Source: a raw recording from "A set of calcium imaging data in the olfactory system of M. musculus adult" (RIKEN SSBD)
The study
Two-photon GCaMP imaging in living adult mice of sensory neurons, their axon terminals in olfactory bulb glomeruli, and mitral/tufted cells, comparing activity during different nasal airflows and odors at several dilutions.

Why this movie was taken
It is one trial of a series that pairs guaiacol or acetophenone with continuous or periodic airflow. Here the odor is acetophenone 1:100 under continuous airflow (both read from the file label); the odor itself may be pulsed. The signal is attributed to mitral/tufted cells, probably dendrites in glomeruli (inferred); GCaMP variant unknown. Both panels show the same 509 x 24 µm strip, 0.66 µm per pixel. Top: fluorescence in gray. Bottom: dF/F against the mean of 47-52 s: black no change, red +30%, yellow +80%, white +150% or more, blue -25%, cyan -50%. The 207 frames are 0.106 s apart, each the mean of 3 scans, covering 47.0-68.8 s of a 76 s recording. Stimulus times were not recorded; odor onset near 54 s is inferred from other sampled trials. There is no motion or bleaching correction, and detector offset is not subtracted, so percentages are approximate. The strip was not chosen for what it shows.

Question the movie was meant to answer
Does fluorescence along the strip change around the presumed odor period under continuous airflow, and if so where, when and in which direction?

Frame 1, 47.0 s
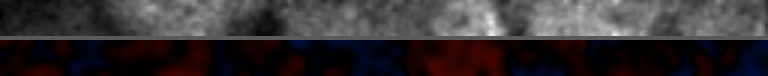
The strip probably crosses several glomeruli of the olfactory bulb, where mitral and tufted cells spread their apical dendrites among the axon terminals of sensory neurons. In the mouse, axons from neurons sharing one odorant receptor converge on the same few glomeruli, so each is a separate input channel. Their glutamate depolarises the dendrites, calcium enters and GCaMP brightens, while periglomerular and other local interneurons restrain both terminals and dendrites. Other work shows that many sensory neurons also respond to the mechanical force of airflow. Steady flow may therefore set a background drive, and this trial asks how acetophenone changes mitral/tufted calcium on top of it.

The dendrites are now in their pre-odor state. Brighter neuropil patches some 50-90 µm wide, matching the median effective glomerular diameter of about 78 µm in young adult mice (PMC12686850), are separated by darker gaps that could be glomerular borders or blood vessels. Resting brightness reflects dendrite density and GCaMP level as much as activity. Most of the tissue scatters weakly around its baseline mean, but one bright patch right of centre sits coherently above it, by only about 6-8%. That could be weak spontaneous or breathing-related input to one glomerulus, though noise or a small tissue shift could mimic it; it cannot be an odor response if onset is near 54 s.

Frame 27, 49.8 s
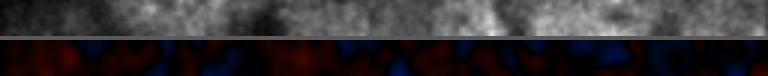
The mitral/tufted dendrites stay at rest, with no glomerulus-sized patch holding a rise or fall through these 2.8 s of presumed pre-odor airflow. The patch that stood 6-8% above baseline at 47.0 s is back to about 2% within 0.1 s and slightly below its mean by 47.2 s, and it later wavers by only about 4% either way. GCaMP in dendrites rarely decays that fast, so noise or a small tissue shift explains the event better than a burst of input.

Elsewhere, weak rises and dips change place from moment to moment without following the patches. Any drive from continuous airflow is therefore either steady, and so absorbed into the baseline mean, or too small to see. In trials of this same strip with one artificial sniff every 0.6 s, most of these territories pulse with each sniff before any odor, by up to about 30% from trough to peak, so a rhythmic airflow drive would be visible here. The quiet state gives a usable reference: a response to acetophenone should outlast this flicker and fill a whole patch.

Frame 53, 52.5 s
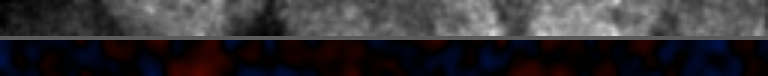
The mitral/tufted dendrites remain at rest up to about 1.5 s before the presumed odor onset, with no glomerulus-sized patch holding a change. At 51.9-52.1 s several patches toward the right sit 2-5% above their mean, but by 52.3 s this has faded and only part of the left bright patch is weakly raised at 52.5 s. A brief rise shared across several patches could be common airflow or breathing-related drive, but it is no larger than the flicker before it.

The largest dips, about 6% at 50.1 and 50.6 s, lie inside two different patches and are each gone within 0.1-0.2 s; another of about 5% touches the edge of the left bright patch at 51.1 s. The tissue pattern stays in register through all of them, so lateral movement is not needed to explain them, and dips this brief and shallow are more likely noise than inhibition. Suppression by acetophenone should be deeper than this, fill a patch and last.

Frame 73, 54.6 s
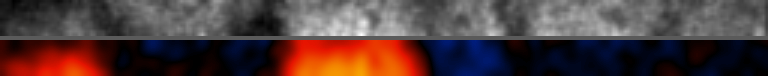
Acetophenone has probably now reached the epithelium: mitral/tufted dendrites in two separate glomerulus-sized territories fill with calcium. Both are still at baseline at 54.5 s; one 0.1 s step later the central patch, about 85 µm wide, stands roughly 25-55% above its mean and the left-end patch about 10-35%. Borders stay in place and the bright patch between them barely changes, so tissue movement or a general airflow surge explains this poorly. Two receptor channels sensitive to the odor, releasing glutamate onto their own dendrites, fit better. So abrupt a rise suggests synchronous input, though odor timing remains inferred.

The dim left end is therefore responsive neuropil, not merely a border or vessel. Its resting signal is low, so its percentages are the least certain.

The patch just right of the central one dims by about 7%. Interneurons driven by the active glomerulus could be suppressing it, but this patch dipped as far at 53.5 s with no odor response to drive it, so the decrease must last to count.

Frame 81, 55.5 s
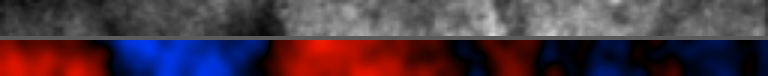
The acetophenone response peaks sharply and then relaxes, while suppression builds in the territory between the two responders. Mitral/tufted dendrites of the central glomerulus reach about 75-120% above baseline at 54.7 s, lose nearly half of that by 54.95 s, pause at 35-40% until 55.3 s, and hold about 20% by 55.5 s. The left-end glomerulus peaks lower and declines more gradually. So fast a fall points to a quick indicator and an onset burst, cut short by periglomerular inhibition or by fading sensory input.

The territory between them darkens across its interior to about -15 to -20% by 55.5 s, with its borders in place. Interneurons could be silencing tonic, perhaps airflow-driven activity. Reduced sensory glutamate is at least as likely, because imaging of both signals in other mice found that suppressed mitral/tufted calcium nearly always accompanied suppressed glutamate (PMC8059884).

The dip right of the central glomerulus did not last: that patch brightened by about 20% at 54.8-55.0 s, then fell just below baseline by 55.3 s. Its right-hand neighbour did the opposite, dimming to about -13% at 55.0 s and returning to baseline by 55.3 s, and the territory beyond that rose by about 13% at 55.1 s. The odor therefore reaches most of the strip, with different signs and delays.

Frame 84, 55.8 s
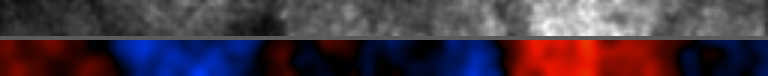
A third glomerulus now bursts as the first response dies away. Mitral/tufted dendrites in the bright territory toward the right, close to baseline at 55.7 s, rise together to roughly 20-30% above it at 55.8 s. The rise takes one 0.1 s step and fills a territory about 85-90 µm wide, while its borders hold and its neighbours do not brighten, which argues against movement. This territory dimmed at 55.0 s, recovered at 55.3 s and dipped slightly again at 55.6 s, so the burst grows out of a fluctuation that began with the odor response. Input arriving in pulses, with excitation building from one pulse to the next, would fit; release from early inhibition could contribute. Whether it recurs should help decide.

The patch between it and the central glomerulus rose weakly at 55.6 s and now falls to about -10%. The central glomerulus is back near baseline and the left-end one only about 10% up, so their excitation was transient. The territory between those two stays at about -15%; its suppression outlasts the central burst, suggesting sustained inhibition or loss of tonic drive.

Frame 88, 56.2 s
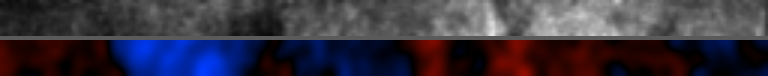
The third glomerulus's burst ends almost as fast as it began. Calcium in its mitral/tufted dendrites peaks at 55.9 s, roughly 20-40% above baseline across the territory, and falls to about 5-10% by 56.1 s. A transient of some 0.3 s suggests one synchronous volley, ended by local inhibition or loss of drive and reported by a quick indicator.

The neighbour between this territory and the central glomerulus dims by about 10-15% at 55.8-55.9 s, then climbs slightly above baseline at 56.1-56.2 s as the burst fades. Its three rises so far, near 54.95, 55.6 and 56.2 s, are about 0.6 s apart. That is the period of the artificial sniffs in periodic-airflow trials of this strip, so the odor itself is probably reaching the nose in pulses even though the airflow is labelled continuous. Lateral inhibition from the burst could deepen the neighbour's dip, but the neighbour was already cycling before the burst began.

The suppressed territory between the two early responders stays at about -15 to -20%, little affected by this burst, so its suppression is probably a separate, sustained process.

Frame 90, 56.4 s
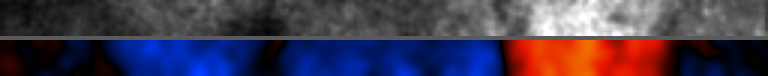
The third glomerulus bursts again, about half a second after its last onset and more strongly. Calcium in its mitral/tufted dendrites climbs from near baseline at 56.2 s to roughly 25% above it at 56.3 s, then 25-45% by 56.4 s, across the whole territory and with sharp, steady borders. Recurrence makes an isolated spontaneous event unlikely. Odor arriving in pulses would explain it most simply, since the neighbouring territory has cycled about every 0.6 s since the odor response began; breathing or intrinsic bursting remains possible.

That neighbour, toward the central glomerulus, again loses calcium as this burst grows, from slightly raised to about -10 to -20%. The repeat of the 55.8 s pairing fits lateral inhibition, but opposite responses to one pulsed input would look the same. The central glomerulus, an early responder, also dips to about -10 to -15%, perhaps from inhibition or adaptation after its burst. The territory between the early responders stays at about -15 to -20%, little affected by the bursts.

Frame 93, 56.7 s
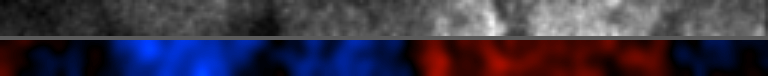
The third glomerulus's second burst ends as its neighbour toward the central glomerulus becomes active. Calcium in the third glomerulus's mitral/tufted dendrites stays near its peak until 56.5 s, then falls to about 15-20% above baseline at 56.65 s and 10% by 56.75 s, again a transient of about 0.3-0.4 s. The neighbour climbs from about -10 to -15% to 10% above baseline, most strongly along its edges.

This second cycle of alternation makes coincidence less likely. The neighbour rises as the third falls, with no clear lead by either. It could be rebounding from lateral inhibition, or the two could be driven at opposite phases of one pulsed input. The second is easier to defend: when airflow alone is pulsed in trials of this strip, the same two territories already brighten in near-opposite phase before any odor.

The central glomerulus stays at about -10% as the burst fades, so inhibition from the third does not by itself explain its low level; adaptation or suppression after its own burst fits better. The territory between the early responders holds at about -18%.

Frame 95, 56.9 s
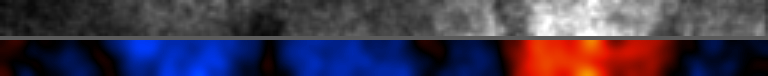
The third glomerulus starts a third burst. Calcium in its mitral/tufted dendrites rises from about 10% above baseline at 56.75 s to 15% at 56.85 s, then 20-40% by 56.95 s, with steady borders. Onsets near 55.75, 56.3 and 56.85 s suggest a beat of 0.5-0.6 s, making isolated spontaneous events unlikely. The neighbour's peaks, now including 56.75 s, are 0.6 s apart. Anaesthetised rodents usually breathe at 2-4 Hz (PMC7378796), somewhat faster, and continuous nasal airflow should deliver little rhythm of its own. Pulses of acetophenone at the 0.6 s sniff cycle used in this series are the likeliest source, because guaiacol under the same continuous airflow drives these territories at the same period.

The neighbour toward the central glomerulus again reverses, from about 10% above baseline to -5%, its decline beginning as the burst starts. Across three cycles this alternation is consistent, though lateral inhibition and opposite phases of one pulsed input still both fit.

The central glomerulus deepens slightly, from about -8 to -13%, in step with its neighbour, so part of its signal follows the rhythm or light scattered from that neighbour. The territory between the early responders stays at about -18%.

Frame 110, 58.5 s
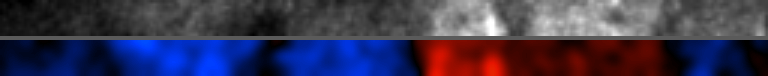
Two adjacent glomeruli keep trading activity without a break. Calcium in the third glomerulus's mitral/tufted dendrites peaks at about 40% above baseline at 57.1 s, 37% at 57.7 s and 33% at 58.2 s, falling to 10-15% between volleys. The neighbour toward the central glomerulus does the reverse each time, rising to 15-20% at 57.4, 57.9-58.0 and 58.55 s and dropping to about -10% at each of the third's peaks. The cycle stays close to 0.6 s.

Such regularity fits repeated odor pulses at the sniff period used in this series better than loosely coupled local bursting or variable breathing. The neighbour's strict opposition could come from lateral inhibition, or from a fixed difference in how quickly, and with which sign, the two channels respond to each pulse. The third never returns to baseline between volleys, so excitation probably carries over from one pulse to the next.

The central glomerulus settles at about -13 to -18%, slightly deeper at each of the third's peaks and shallower with the neighbour's, a ripple of a few percent on sustained suppression. The territory between the early responders stays at about -16 to -21%.

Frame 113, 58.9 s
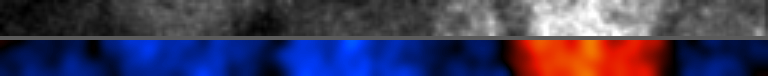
The third glomerulus bursts again while its neighbour toward the central glomerulus falls quiet. Calcium in the third's mitral/tufted dendrites climbs from about 10% above baseline to 15% at 58.65 s, then nearly 30% at 58.75 s and 25-45% by 58.9 s, with steady borders. This peak comes about 0.6 s after the 58.2 s one, so the rhythm continues unchanged, as repeated odor pulses would produce.

The neighbour drops from about 20% to 16% at 58.65 s, when the two are nearly level, and reaches -5 to -10% by 58.9 s. Its decline starts while the third is only weakly raised, so its own burst may simply be ending. Decay alone should stop near baseline, however; the undershoot suggests added lateral inhibition or a withdrawn phase of tonic drive.

The central glomerulus stays suppressed and sinks from about -15 to -20% as its neighbour falls, so it carries a small part of the same rhythm. The territory between the early responders remains near -17% with little change.

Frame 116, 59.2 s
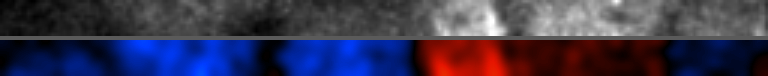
The pair trades again: the third glomerulus's burst ends and its neighbour toward the central glomerulus takes over. Calcium in the third's mitral/tufted dendrites drops from 35-55% above baseline to about 25-40% at 59.0 s, 10-20% at 59.1 s and 5-10% by 59.2 s. The neighbour rises from about -5 to -10% to near baseline at 59.0 s, then to 20-30%. It starts recovering while the third is still strongly raised, so it need not wait for that burst to finish; early fading of inhibition or its own phase of a shared rhythm both fit.

The two are not mirror images. The third's recent troughs stay slightly above baseline, whereas the neighbour swings below it, so the third probably has more net excitation.

The central glomerulus and the territory between the early responders stay at about -15 to -25%. The left-end glomerulus is also weakly below baseline, roughly -5 to -12%, perhaps its own after-burst suppression, though uncorrected bleaching could contribute.

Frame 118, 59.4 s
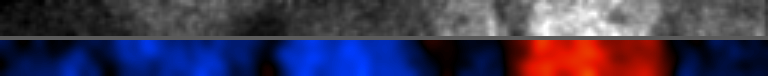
The third glomerulus fires another volley, and its neighbour toward the central glomerulus shuts down again. Calcium in the third's mitral/tufted dendrites rises from about 6% above baseline at 59.2 s to 14% at 59.3 s and nearly 30% by 59.4 s, across the whole territory and with steady borders. The neighbour's latest peak, at 59.2 s, follows its last by about 0.6 s, so the rhythm holds at about 1.7 Hz. A beat this steady suits repeated odor pulses better than coupled local bursting or variable breathing.

The neighbour falls from about 20% to roughly level with the third at 59.3 s, then to baseline or just below. As at 58.65 s, its decline begins while the third is only weakly raised, so lateral inhibition from the burst is unlikely to be the sole cause, though it may complete the drop.

The central glomerulus sinks from about -15 to -19% as the neighbour falls, while the territory between the early responders eases from about -19 to -16% as the third rises. Both are ripples of a few percent on steady suppression: pulsed input probably still reaches these channels weakly, though scattered light from the bright pair could add to it in the adjoining central glomerulus.

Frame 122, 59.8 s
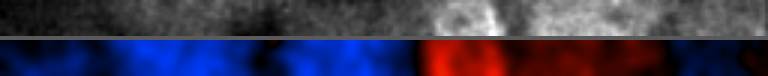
The active pair hands over again: the third glomerulus's volley peaks and collapses, and its neighbour toward the central glomerulus bursts. Calcium in the third's mitral/tufted dendrites peaks at 59.5 s, about 20-40% above baseline, then falls to nearly 20% at 59.6 s and roughly 8% by 59.7-59.8 s. The neighbour is slightly below baseline at that peak, crosses above it at 59.6 s and holds about 15-30% from 59.7 s. It recovers as the third falls, which fits release from lateral inhibition; opposite phases of one pulsed input would look the same.

The neighbour again rises most along its edges, around a darker core. Responsive dendrites may be denser at its rim, with a vessel or unlabelled cells inside.

The territory between the early responders returns from about -16 to -20%, and the central glomerulus eases from about -20 to -15%. These small opposite swings keep time with the pair, so both channels stay suppressed overall yet still receive, or reflect, a trace of the pulsed drive.

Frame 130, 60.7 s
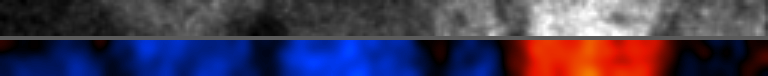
The active pair completes one exchange and most of another, and the third glomerulus's volleys vary in strength. Calcium in its mitral/tufted dendrites rises from about 10% above baseline to 17% at 59.9 s and nearly 25% at 60.0-60.1 s, sinks to 5% at 60.4 s, then climbs again to about 35% by 60.7 s. The cycle stays close to 0.6 s. Each time the middle of the territory brightens most, so tuft dendrites there are probably denser or more strongly driven.

The neighbour toward the central glomerulus drops to about -5% during the weaker volley, recovers to 20% at 60.4 s, and is back near -6% while the stronger one is still rising. Troughs that are alike despite different volleys give little support to inhibition graded with the third's activity; opposite phases of one pulsed input fit at least as well.

The central glomerulus stays at about -16 to -19% and the territory between the early responders at roughly -14 to -19%, so their sustained suppression persists through both volleys.

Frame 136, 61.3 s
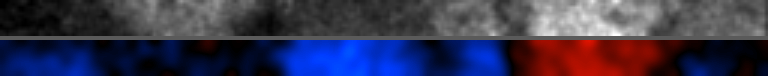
The alternation breaks: the third glomerulus fires a longer volley and, as it wanes, its neighbour toward the central glomerulus misses a beat. Calcium in the third's mitral/tufted dendrites peaks at 60.8-60.9 s, roughly 40% above baseline, then slides to about 30% at 61.1 s and 18% by 61.3 s. Earlier volleys collapsed within about 0.2 s, so firing tapers here instead of being cut off.

The neighbour, which peaked every 0.6 s until 60.4 s, should have peaked again near 61.0 s but stays at about -12%, even though at 59.6 s it was already above baseline with the third at a similar level. Release from lateral inhibition alone therefore does not set its bursts; it also needs excitatory drive, now missing. The odor pulses have probably just stopped: the neighbour's ten peaks span about 6 s, and in guaiacol trials of this strip under the same airflow the last pulse also falls at 60.2-60.5 s.

The territory between the early responders eases from about -14 to -3%, while the central glomerulus holds near -22%. Their suppression may thus have separate sources, one lifting as soon as the odor fades and the other outlasting it.

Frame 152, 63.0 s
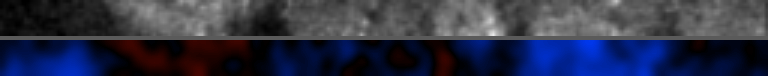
The odor-period activity pattern is now unwinding, probably because the acetophenone pulses have ended, though odor offset was not recorded. The third glomerulus's mitral/tufted dendrites drop from about 18% above baseline to baseline by 61.6 s, then sink steadily to roughly -16% by 63.0 s without another burst. The neighbour toward the central glomerulus settles near baseline, so the alternation stops in both partners. It therefore depended on pulsed odor reaching the nose and did not continue as a rhythm of the local circuit.

The suppressed territories recover meanwhile. The central glomerulus climbs gradually from about -22% to near baseline, its side toward the neighbour leading, while the territory between the early responders wavers and then edges about 5% above baseline by 62.6 s. Waning inhibition or returning tonic drive fits. Such reversibility, with the tissue pattern still in register, makes bleaching or a lasting focus shift unlikely as the main cause of their dimming.

The third's undershoot resembles the central glomerulus's earlier suppression after its burst. The left-end glomerulus remains low, around -10%, so recovery is not uniform.

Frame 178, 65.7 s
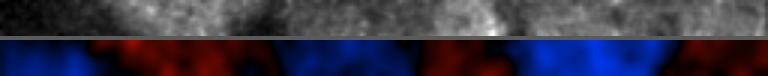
The field has not returned to its pre-odor state: glomeruli now diverge slowly, and no fast volley occurs. Mitral/tufted dendrites in the territory between the early responders, suppressed during the odor period, overshoot from about 4% above baseline to 15-17% at 65.3-65.4 s, then ease to about 10%. This could be rebound after inhibition or recovered tonic, perhaps airflow-driven, input.

The central glomerulus hovers around or just above baseline at 63.6-64.4 s, but sinks to about -7% by 65.7 s, so its recovery is not stable. It falls as the territory between rises, the reverse of their onset pairing; mutual inhibition is possible, but slow focus drift remains an alternative.

The third glomerulus stays at -16 to -20%, too long for a brief after-burst effect; adapted sensory input or lasting inhibition is likelier. In other mice, reduced glomerular responses after prolonged odor were traced to adaptation of the sensory neurons (PMC4585128). The right-hand neighbour rises to about 10% at 65.3 s and partly fades. Left-end dendrites stay near -10%, while the neighbour toward the central glomerulus is weakly raised, so uniform bleaching cannot explain the pattern.

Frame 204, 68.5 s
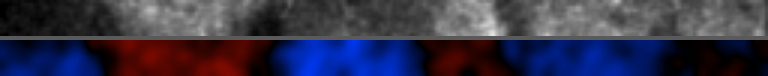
The mitral/tufted dendrites keep drifting slowly apart, glomerulus by glomerulus, instead of settling to their pre-odor level. Calcium in the central glomerulus sinks almost steadily, from about -7% to -16 to -18% by 68.5 s, close to its odor-period low with no new burst before it. Suppression after a burst is therefore not a sufficient explanation for such lows; slow loss of tonic drive or lingering inhibition could contribute, as could focus drift.

The territory between the early responders holds roughly 13-20% above baseline at 66.0-67.1 s, then wavers between 10 and 17% while the central glomerulus keeps falling. The two no longer move as opposites, which weakens the mutual inhibition I suggested. The third glomerulus recovers only slightly, to about -12%, so its depression lasts.

The left-end dendrites stay near -8%, while the third's two neighbours only waver near or just above baseline. The alternating volleys do not return in this interval.

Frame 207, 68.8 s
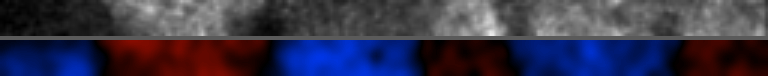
The mitral/tufted dendrites end the movie in the same divided state, with each glomerulus-sized territory holding its own level. Calcium stays about 11-15% above baseline between the early responders, roughly -16% in the central glomerulus, -12% in the third and -9% at the left end. The third's right-hand neighbour sits about 5% up, no more than its earlier wavering. No volley starts, and none has occurred for more than seven seconds.

Some 14 s after the first odor response, the bursts have gone while the slow offsets remain. Quick volleys and slow shifts therefore probably have different causes: pulsed odor input, shaped by local inhibition, for the first, and changed tonic drive, sensory adaptation or lingering inhibition for the second. Opposite signs in adjacent territories rule out uniform bleaching, though focus drift could still contribute. Part of the late pattern does follow the odor: the third and left-end glomeruli also end depressed in two acetophenone trials with periodic airflow, but not in two guaiacol trials. The central glomerulus's late fall is not repeated there, so its cause stays open.

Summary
Mitral and tufted cells receive glutamate from sensory axons in glomeruli, where interneurons limit and redistribute activity. From 47.0 to 54.5 s, under presumed airflow alone, the dendrites showed only weak, short fluctuations of a few percent. At 54.6 s two separate glomerulus-sized territories filled with calcium; the central one peaked near 75-120% above baseline at 54.7 s and was back near baseline by 55.8 s. The territory between them fell to about -15 to -20%, and the central one later became equally suppressed.

From 55.8 to about 61 s a third glomerulus fired repeated volleys of roughly 25-40%, about 0.6 s apart. Its neighbour toward the central glomerulus rose each time it fell, peaking ten times from 54.95 to 60.4 s, and the exchange held without a break until the neighbour missed its beat near 61.0 s. By 61.6 s the volleys had stopped, and the third then sank below baseline. Slow shifts of different sign persisted to 68.8 s. Odor arriving in pulses, shaped by local inhibition, probably explains the volleys; changed tonic drive or adaptation may explain the slow shifts.

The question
Yes: fluorescence changes in both directions around the presumed odor period, differently in each territory. Rises begin at 54.6 s in the central and left-end glomeruli. The territory between them is suppressed from about 55.2 to 61 s, and the central one from about 56.4 to 62.5 s. The neighbour cycles from 54.9 to 60.4 s and the third bursts from 55.8 to about 61 s (58.5 and 60.7 s show their opposite states). Slow offsets remain at 68.8 s.

The movie answers where, when and in which direction clearly. Attribution to acetophenone is supported but incomplete: two acetophenone trials with periodic airflow repeat the onset bursts, the sustained suppressions and the third's activation, whereas in guaiacol trials the territory between the early responders is excited and the third is not. Stimulus times are missing and no odor-free trial was available. Continuous airflow removes the 0.6 s pre-odor rhythm seen under periodic airflow, but any steady drive is hidden in the baseline.

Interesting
1. Adjacent glomeruli alternate at about 1.7 Hz although airflow is nominally continuous. The rhythm is absent before and after the odor period and has the 0.6 s period of the artificial sniffs, and guaiacol under continuous airflow shows it too, so pulsed odor delivery is the likeliest source. The opposite phase also appears before odor when airflow is pulsed, so odor-driven lateral inhibition is not required. I am confident of the alternation, fairly confident of the pulsed drive, and unsure what sets the phase. Record respiration and odor concentration, then silence short-axon or periglomerular cells.

2. The central glomerulus switches from the strongest onset burst to lasting suppression. Inhibition following excitation, or sensory adaptation, could do this; in other mice suppressed mitral/tufted calcium usually accompanied reduced glutamate input (PMC8059884). I am sure of the sequence and unsure of the mechanism. Image sensory terminals in the same glomeruli, and repeat with GABA receptors blocked.

3. Neighbouring territories hold different slow offsets after the volleys end, perhaps reflecting altered tonic airflow drive or adaptation. The third glomerulus's depression recurs with acetophenone, so my confidence in it is moderate; the central glomerulus's late fall does not recur, and focus may drift. Use a calcium-insensitive reference label, repeated trials and airflow-only controls.

